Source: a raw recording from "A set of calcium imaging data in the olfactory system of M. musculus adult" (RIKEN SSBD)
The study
In vivo two-photon GCaMP imaging (Olympus FV1000) of the adult mouse olfactory system, from sensory neurons in the epithelium to mitral/tufted cells in the bulb, comparing activity during nasal airflow and during odors.

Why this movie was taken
It is one of a series of repeated trials at airflow rates 50, 100 and 200 (probably mL/min); this is rate 100, field posterior2, trial 4. It was not chosen for what it shows and may be uneventful. It films olfactory sensory neuron axon terminals in olfactory bulb glomeruli; GCaMP variant and mouse line are not given. Both panels show the same 509 x 509 µm field (1.99 µm per pixel). Left: fluorescence in gray, lightly smoothed. Right: dF/F against the mean of 0-9 s (4 µm blur): black no change, red +12%, yellow +32%, white +60% or more, blue -10%, cyan -20%. 104 frames, 0.429 s apart, 0.0-44.2 s, 3-frame running mean. Stimulus times are not recorded; onset near 13 s is only inferred from sampled trials of the series, and the end is unknown. No motion or bleaching correction. Single sniffs cannot be resolved; fast flicker or banding may be aliasing.

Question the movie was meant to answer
Does calcium in these axon terminals change during nasal airflow at this rate and, if so, where and when?

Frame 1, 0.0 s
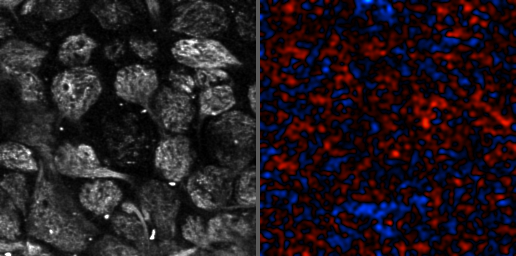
Olfactory sensory neurons send their axons from the nasal epithelium to the bulb, where axons sharing an odorant receptor converge into glomeruli. The GCaMP-filled terminals form the rounded, textured territories here, mostly 60-100 µm across. Tapering strands entering some of them are probably axon bundles, while the dark gaps likely hold periglomerular cell bodies, vessels and other unlabelled tissue.

When spikes reach these terminals, voltage-gated calcium channels open, and the calcium both brightens GCaMP and drives glutamate release onto mitral, tufted and periglomerular cells. Local interneurons can restrain that entry through presynaptic GABA-B and D2 receptors. From other work, many sensory neurons also respond to airflow pressure through their odorant-receptor cAMP cascade, so airflow alone could activate some glomeruli; this trial tests which ones, and when.

For now the terminals appear to be at rest. Differences in raw brightness between glomeruli may reflect GCaMP expression, axon density or resting calcium, so they do not rank activity. The dF/F changes are weak, mixed in sign and mostly finer than a glomerulus, as expected from noise. A patch slightly below baseline among the lower-middle glomeruli could be a small spontaneous calcium fluctuation or slight tissue movement; one frame cannot separate them.

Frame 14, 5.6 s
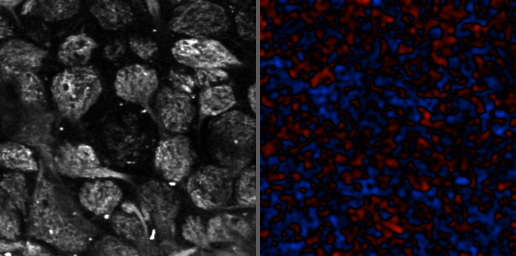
The sensory axon terminals stay at rest: no glomerulus holds a calcium rise or fall across these 5.6 s. The weak dF/F changes reverse sign within about a second and cross glomerular borders and the gaps between them. Input through one odorant receptor should instead lift a whole glomerulus together, because its axons converge there.

The dip among the lower glomeruli had largely gone by 0.9 s and did not return as a coherent patch. It spread sideways over several glomeruli, so brief tissue movement or scan noise is more likely than calcium leaving one set of terminals. The similar faint dip now crossing the upper-middle glomeruli deserves the same caution.

Rest here does not mean silence. In other work, sensory neurons fire spontaneously at low rates, driven partly by basal receptor activity. Unsynchronised spikes across thousands of axons would average into a steady glomerular calcium level, and because these frames help set the baseline, dF/F would hide it.

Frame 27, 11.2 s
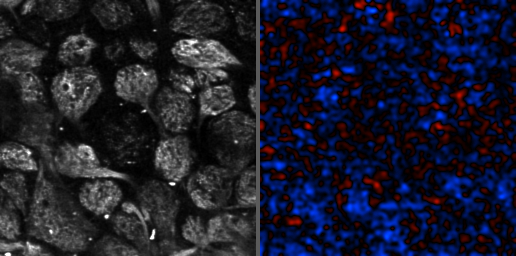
The sensory axon terminals still show no calcium rise that fills a glomerulus, so nothing here suggests synchronised receptor input before the inferred airflow onset. Weak gains among the lower glomeruli around 8.6-9.4 s gave way to a dip by 11.2 s. That dip covers several glomeruli and the tissue between them, so a slight focus shift, perhaps from breathing or pulse, fits better than terminals with different receptors losing calcium together.

One candidate is more local: a glomerulus right of centre, just below the small bright cluster, stayed patchily below baseline from about 7.3 to 10.3 s, then broke into mixed signs. A dip this lasting and roughly territory-sized is harder to dismiss as scan noise. It could reflect a lull in spontaneous firing or stronger presynaptic inhibition, but it is faint and incomplete, and local tissue movement could mimic it. The glomeruli otherwise keep their shape and texture, so there was no large displacement.

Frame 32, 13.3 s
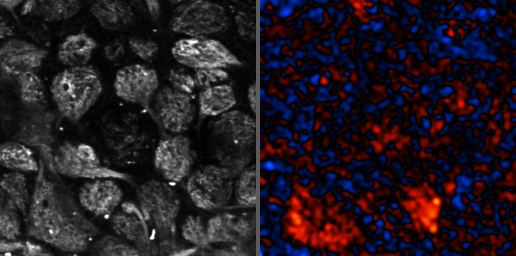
Sensory axon terminals in at least two glomeruli are now taking up calcium together, the first coherent input of the trial. Between 12.9 and 13.3 s, mean dF/F steps from slightly below baseline to about 5% across the large tapering glomerulus at lower left and about 9% in another at lower right of centre. The large, very dim central glomerulus starts in the same frame, at about 4%. The bright round glomerulus between the two responders stays mixed, and the tissue has not shifted measurably, so terminals filling with calcium fit better than movement.

The timing matches the inferred airflow onset. Probably, flow excites the sensory neurons feeding these glomeruli, through pressure on receptor-bearing cilia or trace odor in the air, and their near-synchronous spikes open presynaptic calcium channels. The selectivity suggests that receptor identity matters; in other work about half of glomeruli respond to airflow, with amplitudes that differ between them (PMC13116878). Detector offset left in the ratio makes rises in dim terminals look smaller than they are, so strength cannot be ranked against brighter neighbours. Three-frame averaging blurs the onset by about a frame and may understate this first step.

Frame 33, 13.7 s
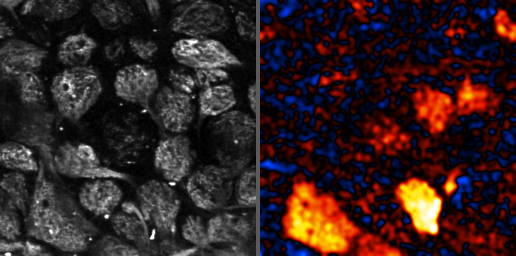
Input is now surging into the first two glomeruli and reaching several more. In 0.4 s mean dF/F in the lower-right responder climbs from about 9% to 43%, and in the tapering lower-left one from about 5% to 24%. Calcium now fills their outlines and stops sharply at the borders, as expected if the axons converging there fire together. A small hole in the lower-left glomerulus stays flat, probably a vessel or unlabelled cell body.

Terminals in two glomeruli right of centre rise about 15%, including the one with the earlier faint dip, as do those at the top-right corner and, more weakly, at the bottom edge. The dim central glomerulus reaches about 7% over much of its territory, an understated value because detector offset dilutes so dim a signal. Its neurons are therefore recruited with the first group, not later.

Many glomeruli, including the bright lens-shaped one, stay near baseline, so the input is selective. A thin crescent at the edge of the round lower-right glomerulus rises about 20% in step with the responders. The tissue has moved less than 0.1 µm by now, so this is more likely a sliver of responding axons than movement.

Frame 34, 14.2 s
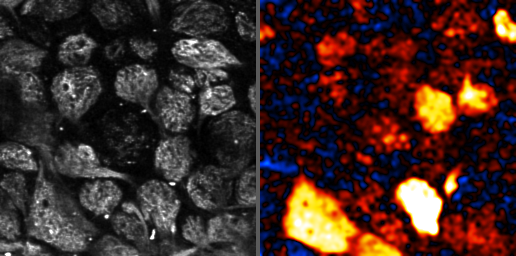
Airflow-timed input keeps building in the glomeruli already responding and begins to recruit weaker ones. Terminals in the lower-right responder now exceed the 60% display ceiling almost throughout, so further calcium gains there are hidden in dF/F. The tapering lower-left glomerulus averages about 45%, and the two right of centre rise from about 15% to 35-40%. The first responders have climbed since about 12.9 s, longer than frame averaging alone would stretch a single step. Probably, continued spiking adds presynaptic calcium faster than pumps clear it, with GCaMP's own kinetics smoothing the rise.

A small round glomerulus at upper left now rises about 10% across its outline, having shown almost nothing at 13.7 s, and a large dim one at upper right and a fan-shaped one at lower right gain about 5%. Their neurons may be less sensitive, or their patch of epithelium reached later by the flow. The dim central glomerulus slows near 9%, although it began with the first responders, so its drive may already be weakening. The bright lens-shaped glomerulus remains near baseline, so recruitment is still selective.

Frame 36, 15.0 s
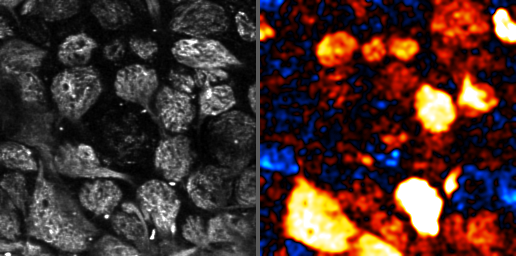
Airflow-linked input is spreading to a later set of sensory axons just as the fastest responses peak. Terminals in two small upper glomeruli, only beginning to rise at 14.2 s, fill with calcium within about 0.8 s, to roughly 17% and 27%, beside the small upper-left one at about 20%. Starting about 0.9 s after the first responders, these neurons probably have higher thresholds or reach the flow later. The right-of-centre glomeruli approach 55%, but the tapering lower-left one topped out near 55% at 14.6 s and has begun to slip, perhaps as calcium clearance or presynaptic inhibition catches up with entry. The dim central glomerulus is already falling, from about 9% to 6%. The same brief pulse recurs in sibling trials, so these axons probably give a short onset response rather than noise.

Calcium is starting to fall elsewhere: the left-edge glomerulus and the one at the lower-right edge have slipped to about 6-7% below baseline, deepening over three frames. Reduced tonic firing or GABA-B/D2 inhibition could lower presynaptic calcium, though a focus shift remains possible.

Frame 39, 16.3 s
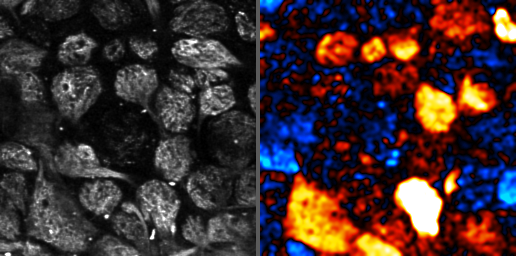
Sensory input has passed its peak in the early responders while the later ones still gain. Over these 1.3 s, mean dF/F in the tapering lower-left terminals falls from about 52% to 28%, and the two glomeruli right of centre fade from about 55% to 36% and 42%. The middle and rightmost small upper glomeruli instead climb to about 23% and 34%, so bleaching or a uniform loss of drive does not fit easily. Probably, calcium-dependent adaptation in the cilia or presynaptic inhibition has reduced entry below clearance in the early group. The lower-right responder stays above the dF/F ceiling, but its unclipped fluorescence crested near 15.2 s and has lost roughly a tenth of its gain, so its terminals are past their calcium peak too. The dim central glomerulus is back at or just below baseline, ending a response of about two seconds.

The left-edge glomerulus falls further, to about 12% below baseline, and one at the lower-right edge to about 15%. The left one's dip ends at its own border, which strengthens the case for a real calcium fall: airflow may quiet its tonic firing, perhaps by removing ambient odor, or terminals may be inhibited. A weaker dip above it fills dim, poorly resolved tissue, so a focus shift remains possible there.

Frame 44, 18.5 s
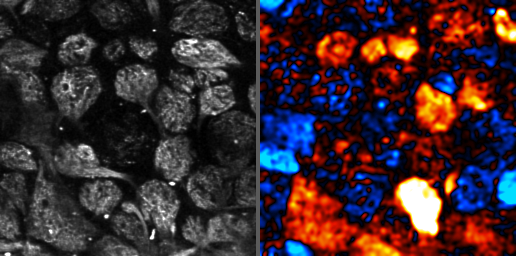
Sensory input is adapting at different rates across glomeruli, while calcium sinks below baseline in more of them. Over 2.2 s, mean dF/F in the tapering lower-left terminals falls from about 28% to 13%, and both glomeruli right of centre drop to about 22-25%. The rightmost small upper glomerulus still creeps up, to about 38%, so the airflow drive probably has not simply ended. A gradual fall suggests that ciliary adaptation or presynaptic inhibition is reducing spike-driven entry. The lower-right responder remains above the dF/F ceiling, but its fluorescence has now lost nearly a third of its gain.

The left-edge terminals level off about 15% below baseline, and the dip above them strengthens behind a clearer border, making a focus shift less likely there. A small glomerulus in the bright cluster falls to about -7 to -10% directly beside a still-active neighbour, and the round lower-right one dips by about 5%. Such opposite signs argue against global bleaching. Lost tonic firing or GABA-B/D2 inhibition recruited by active neighbours could explain them. Tissue has slid about 0.4 µm since the onset, enough to band sharp edges but too little to darken whole territories; the faintest dips, including one beside the tapering glomerulus, could still be drift or bleaching.

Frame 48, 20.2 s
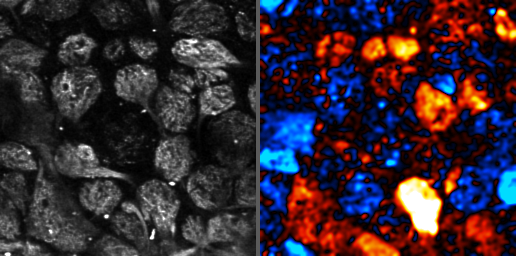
Sensory input keeps adapting in the early responders, and one more set of terminals is losing calcium as a unit. Over 1.7 s mean dF/F in the tapering lower-left terminals slips from about 13% to 7%, and the larger glomerulus right of centre eases to about 19%. The lower-right responder dips under the dF/F ceiling along its upper part, in line with its unclipped fluorescence, which now keeps only about 60% of its peak gain. The rightmost small upper glomerulus still holds near 36% while the small upper-left one breaks up near 9%, so even these later-recruited neurons probably adapt at different rates under continuing drive.

The round glomerulus beside the tapering one, patchy at 18.5 s, now sits about 7% below baseline across most of its outline. That territorial shape weakens my drift or bleaching reading and favours reduced tonic firing or presynaptic inhibition, although slow bleaching could contribute. The left-edge dip has levelled off near -15%, as if entry and clearance had reached a new, lower balance, while the territory above it is still sinking, to about -12%.

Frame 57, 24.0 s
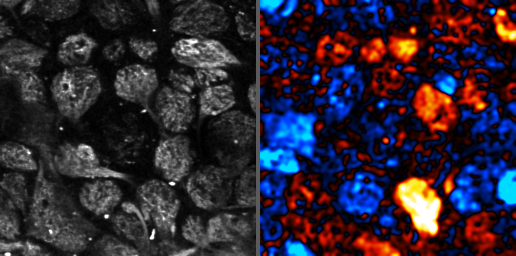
Sensory input first settled into a near-plateau, then dropped in the early responders almost at once. From 20.2 to 23.2 s, the larger glomerulus right of centre held near 20% and the tapering lower-left terminals near 6-7%, so adaptation had largely slowed. By 24.0 s, within about 0.8 s, the first falls to about 14% and the second to about 2%, in fragments; the other glomerulus right of centre drops from about 21% to 12%. The lower-right responder falls below the display ceiling over most of its area, to roughly 35-60%.

The small upper glomeruli have barely reacted: the rightmost, sliding slowly since about 21 s, holds near 28% and the middle one near 14%. Probably the shared drive is ending: as airflow-evoked spiking falls, pumps and exchangers clear presynaptic calcium, more slowly in the late group. Sibling trials at all three airflow rates drop at about this time, so a fixed end to the flow near 23.5 s fits better than chance adaptation or a focus shift.

The left-edge terminals stay near -15%, and the round glomerulus beside the tapering one fills in near -8%. If flow has stopped, their tonic firing or release from inhibition has not yet recovered; slow bleaching may contribute.

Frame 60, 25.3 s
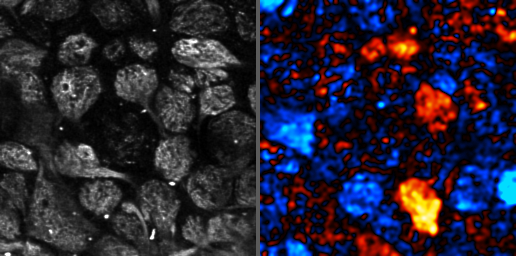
Terminals that lost calcium during the inferred airflow are starting to regain it, while the activated ones keep clearing theirs. The left-edge glomerulus recovers from about -13% at 24.5 s to near baseline by 25.3 s, while the small dipped one in the bright cluster has barely begun, at about -10%. Meanwhile mean dF/F in the lower-right responder falls from about 53% to 33%, and the tapering lower-left terminals fade to scattered weak signal.

Recovery in one group as the other declines fits a shared drive ending: tonic firing probably resumes, or presynaptic inhibition lifts, as evoked spiking fades. Recovery also rules out bleaching as the main cause of the left-edge dip. A thin rise along its upper border leaves room for slight local movement.

Recovery is not general. The dim tissue above, the round glomerulus beside the tapering one and the lower-right edge stay low, so their inputs may recover more slowly, or drift or bleaching contributes. The middle and rightmost small upper glomeruli still hold about 10% and 23%.

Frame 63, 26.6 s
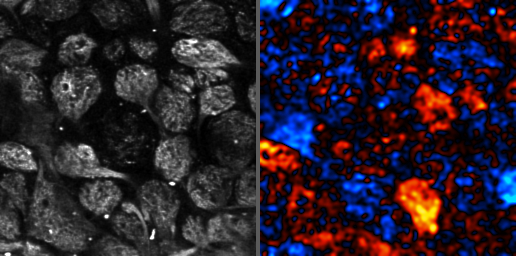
The left-edge terminals do more than recover: they overshoot into a calcium rise as the activated glomeruli keep fading. Starting along the upper border, the gain fills most of the glomerulus by 26.6 s, averaging about 12% above baseline in its core and 20% along that border. The upper-border rise, which I suggested might be movement, now looks more like the start of this territory-wide response, since the glomerulus also brightens in place.

If airflow has stopped, this is probably an off-rebound: sensory neurons silenced during flow resume firing in near synchrony, or presynaptic inhibition lifts and each spike admits more calcium. The same swing appears within a second or so of this time in sibling trials at all three airflow rates, so a spontaneous burst or stray ambient odor fits poorly.

The dim tissue above, the round glomerulus beside the tapering one and the lower-right edge also climb partway toward baseline without overshooting, so recovery is broader than at 25.3 s. The lower-right responder falls further, from about 33% to 25%, while the glomerulus right of centre lingers near 10%, suggesting slow clearance or residual firing.

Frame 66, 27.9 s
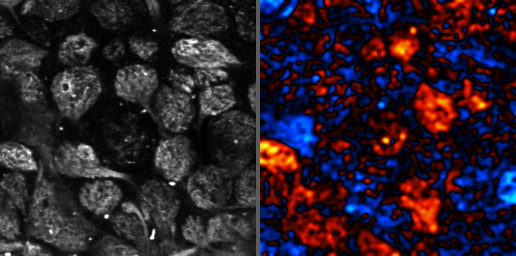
The rebound in the left-edge terminals keeps growing while the strongest responder clears its calcium; fresh input elsewhere is not established. Over 1.3 s mean dF/F in the lower-right terminals falls from about 25% to 12%, with their upper part breaking up first. The larger glomerulus right of centre drifts from about 10% to 13%, and the tapering lower-left terminals, nearly faded at 26.6 s, from about 2% to 5%. Both gains are small, and the whole field brightens by nearly 1% over the same second, so focus could contribute. Sibling trials also show the tapering terminals drifting up by a few percent at this stage, which leaves room for weak renewed firing or relief from presynaptic inhibition.

The left-edge terminals pass from about 12% to 19%, so the overshoot is more than a brief burst: their axons must be admitting calcium faster than it is cleared.

Part of the dim central glomerulus brightens in an arc with one strong spot, perhaps a few active axons or a slight focus shift. The tissue above the left-edge glomerulus and the lower-right edge stay low.

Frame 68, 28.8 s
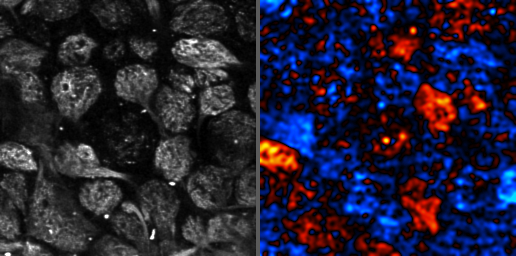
Sensory input persists mainly in the left-edge glomerulus, which holds near 19%, so its axons probably keep admitting calcium as fast as it is cleared. The larger glomerulus right of centre keeps a weaker rise, about 11%. The tapering lower-left terminals slip back to about 3%, as a faint dip of 1-2% spreads over many other glomeruli and the gaps between them. Lost calcium in terminals of one receptor type would not cross borders like this, and a dip of similar size came and went before the airflow. A slight focus or brightness fluctuation is therefore likelier than bleaching, and the small rise and fall of the tapering glomerulus may partly follow it.

The lower-right responder slips from about 12% to 8%, and the rightmost small upper one weakens from about 22% to 13%, consistent with continued clearance.

The central arc and its spots stay fixed, so they are not passing noise, but a few active axons and a lasting focus shift remain equally possible.

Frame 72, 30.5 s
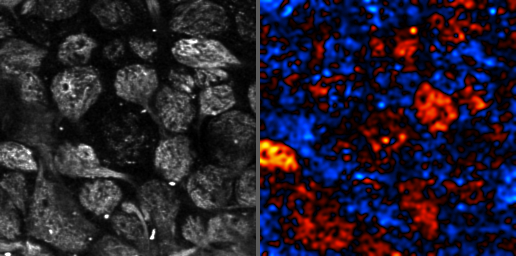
Calcium input stays sustained in the left-edge terminals, while the lower-right responder keeps clearing. The left-edge glomerulus holds near 20%, about four seconds after it filled, so its axons must still be admitting calcium. The lower-right terminals break up to about 7%, close to their resting level, and the larger glomerulus right of centre stays near 11%.

Two glomeruli drift weakly upward. The very dim central one gains a faint, diffuse rise of about 3-4% around its fixed spots, roughly within its outline, and the tapering lower-left one returns to about 5%, strongest across its lower part. Low-level firing resuming in these axons could do this, and the central pattern now looks less like a few isolated axons. However, the field-wide dip is easing by about 1% at the same time. A thin paired dip and rise along the strand below the central glomerulus fits the 0.4 µm tissue shift that built up in the first seconds of airflow, and that pattern can also brighten fixed points. Detector offset understates any rise in so dim a glomerulus, so its small size does not exclude real input, which remains tentative.

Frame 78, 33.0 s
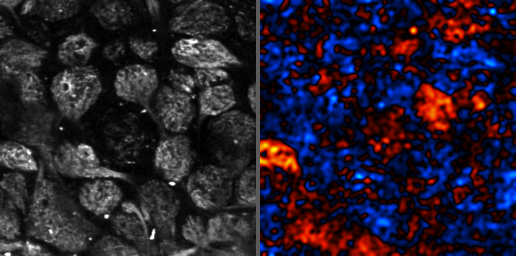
Sensory input to the strongest airflow responder has essentially ended, while a weaker drive persists in other glomeruli. The lower-right terminals fragment to scattered signal near baseline by about 32 s. Since about 23.6 s their rise has halved roughly every two seconds, slower than in the top-right corner terminals, which lost about four-fifths of theirs within 1.7 s. Both carry the same indicator, so GCaMP decay alone does not set this pace; firing in the lower-right axons probably tapered off, or their terminals clear calcium more slowly.

Meanwhile the tapering lower-left terminals keep about 4% on average, mostly along their base, and a neighbouring bottom-edge glomerulus about 7%. The larger glomerulus right of centre holds near 11-14%, and the left-edge one eases from about 21% to 16%. Because the lower-right responder stays out, continuing airflow at its original strength fits poorly, unless those neurons have adapted. Sibling trials leave the same glomeruli weakly raised at this stage, so an after-effect of airflow fits better than spontaneous firing or chance odor.

The central glomerulus's brightest spots fade by 33.0 s while its weak diffuse rise remains. With the paired shift signal nearby persisting, its activity stays uncertain.

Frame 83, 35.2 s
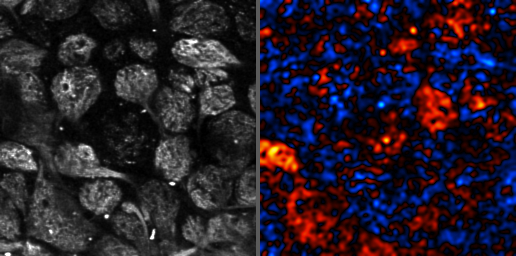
Sensory input stays near steady state in the responding glomeruli, with only a slight drift in a few others. The left-edge terminals hold about 17%, roughly nine seconds after they filled, and the larger glomerulus right of centre stays near 9%. Calcium that persists this long implies continuing entry, probably from sustained firing in those receptor types rather than a brief off-rebound alone.

The tapering lower-left terminals extend their weak rise from the base up one flank, averaging about 6%. The lower part of the former strongest responder regains a small faint patch, too incomplete to call renewed input. The lower-right edge glomerulus moves most of the way back to baseline, so some of these gains may share a slow focus drift.

In the central glomerulus the fixed spots return, one to about 30%, over a diffuse rise of only about 4%, reversing the change I noted at 33.0 s. With the banded shift signal still beside it, slight movement of bright axon points now fits better than territory-wide firing.

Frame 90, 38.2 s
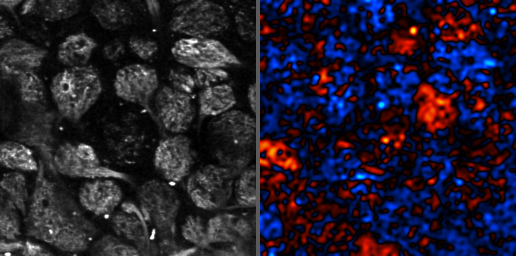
Low-level sensory input is fading from the tapering lower-left terminals and from the left-edge rebound, while a weak drive continues elsewhere. The tapering glomerulus thins from 36.0 s, survives longest along one flank, and is only scattered signal by 38.2 s. The adjoining bottom-edge glomerulus holds near 7%, and the larger one right of centre near 12%. Sibling trials at this rate and at the lower one lose the tapering terminals' weak rise at about the same stage. These receptor types therefore probably follow their own repeatable after-course of the airflow, rather than firing spontaneously or to chance odor.

The left-edge terminals weaken from about 17% at 35.2 s to 10%, with small gaps opening. Calcium entry probably still continues about twelve seconds after they filled, but is now slipping below clearance.

A faint dip again spreads across several glomeruli by 37.8 s, and the paired shift signal along the strand persists. Slight focus drift may thus account for part of the tapering glomerulus's loss, as at 28.8 s, and for the disappearance of the small patch in the former strongest responder.

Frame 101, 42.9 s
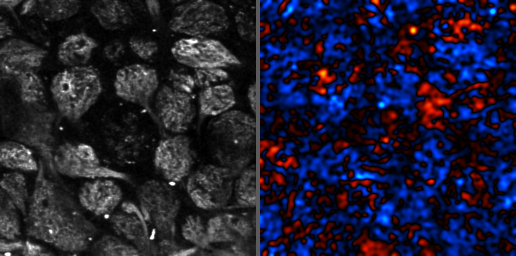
Sustained input is now waning in the two glomeruli that held it longest. The left-edge terminals continue a steady decline, from about 10% at 38.2 s to 7% at 40.3 s and a patchy 3-4% by 42.9 s, some sixteen seconds after filling. The larger glomerulus right of centre stays near 12% through 41.2 s, then eases to a broken core near 7%. Their axons probably fire less, so pumps and exchangers outpace calcium entry. A faint dip of about 1% again crosses several glomeruli and the shift signal along the strand persists, so focus drift may account for part of the later step.

The bottom-edge terminals remain near 7%, arguing against a complete loss of drive. The tapering lower-left ones rise weakly and incompletely around 40 s and fade again, too little to count as input. A spot at the upper edge of the glomerulus with the dark hole strengthens around 42 s without filling its territory, so local axon movement fits as well as calcium entry.

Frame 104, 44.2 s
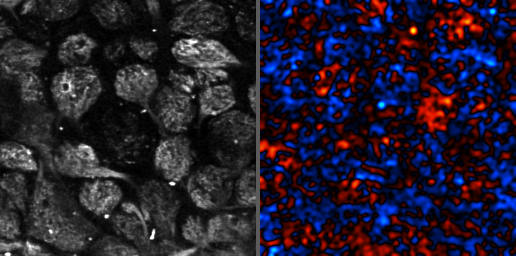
Sensory input is nearly back to rest at the end of the trial. The larger glomerulus right of centre stays near 8%, essentially unchanged since 42.9 s, so its axons may still admit a little calcium through ongoing firing. The left-edge and bottom-edge terminals keep only about 4-5%, patchily.

The round glomerulus beside the tapering one, long below baseline, is now back at it on average, with a weak patchy gain inside. Tonic firing may have returned, but the shift signal along the adjoining strand and an easing field-wide dip make focus drift an equal possibility for the last step.

Overall, calcium changes selectively around the inferred airflow: some terminals rise from about 13 s and later adapt or fade, while others dip, one then rebounding for many seconds. The same glomeruli follow nearly the same course in sibling trials, so the pattern is locked to the trial's stimulus rather than spontaneous. Receptor-dependent excitation and suppression fit, but without stimulus times or a no-flow comparison, airflow itself is not proven to be the cause.

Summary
Olfactory sensory neurons send axons that converge by odorant receptor into glomeruli. Spikes open presynaptic calcium channels there, brightening GCaMP and driving glutamate release. From 0 to about 12.9 s, no glomerulus showed a coherent calcium rise. At 13.3 s, terminals in the tapering lower-left, the lower-right and, weakly, the dim central glomeruli began filling together; the central response lasted only about two seconds. By 14.2 s, two glomeruli right of centre had joined, the lower-right one exceeded +60%, and small upper glomeruli were starting, while many others stayed near baseline. The fastest responders peaked at about 14.6-15.2 s and then faded, probably through ciliary adaptation or presynaptic inhibition, as calcium fell 10-20% below baseline in a few others. Near 24 s the early responders dropped together, probably because the drive ended. The left-edge terminals then swung from about -15% to +12% by 26.6 s and about +20% by 30 s, declining gradually after 35 s. The strongest responder returned near baseline by about 32 s. By 44.2 s only weak rises of 4-8% remained.

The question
The movie answers largely yes. Calcium clearly changes in some terminals: the quiet frame at 0.0 s contrasts with 14.2 s, when rises fill whole glomeruli at lower left, lower right, right of centre and the top-right corner. At 24.0 s, rises persist in several glomeruli while the left-edge, lower-right-edge and other territories lie below baseline. At 30.5 s the left-edge glomerulus is raised instead. Onset near 13 s matches the inferred airflow. Two sibling trials at this rate, and one each at 50 and 200, show the same glomeruli rising, dipping and rebounding at nearly the same times, with an offset near 24 s, so the response is stimulus-locked and not spontaneous. However, stimulus times are unrecorded and there is no no-flow control, so trace odor in the air cannot be separated from flow. Detector offset makes dim terminals' changes look too small. A tissue shift of about 0.4 µm and field-wide fluctuations of 1-2% may affect weak, late changes. Single trials at the other rates do not establish rate dependence.

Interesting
First, the left-edge terminals lost calcium, then stayed above baseline for over fourteen seconds. Tonic firing may be suppressed during flow and released afterward, or presynaptic inhibition may lift. The sign reversal is firm, since it recurs in every sibling trial compared; the cause is unknown. Recorded flow times, trials with and without GABA-B and D2 blockers, and recordings from the matching sensory neurons would test this.

Second, small upper glomeruli began about 0.9 s after the first responders, and the rightmost kept rising to about 38% near 19-21 s while the early ones faded. Receptor sensitivity or position in the epithelium could set this timing. The delay is moderately certain. Faster imaging across flow rates, using receptor-tagged axons, could separate the two.

Third, after the drop near 24 s the lower-right responder halved roughly every two seconds, whereas the top-right corner lost four-fifths of its rise in 1.7 s, and the larger glomerulus right of centre kept about 10% for most of the remaining trial. Firing may outlast the drive in a receptor-specific way, or terminals may clear calcium at different rates. Confidence is moderate. Respiration recording, odor-filtered air and a motion-reference dye would help exclude sniffing, ambient odor and drift.

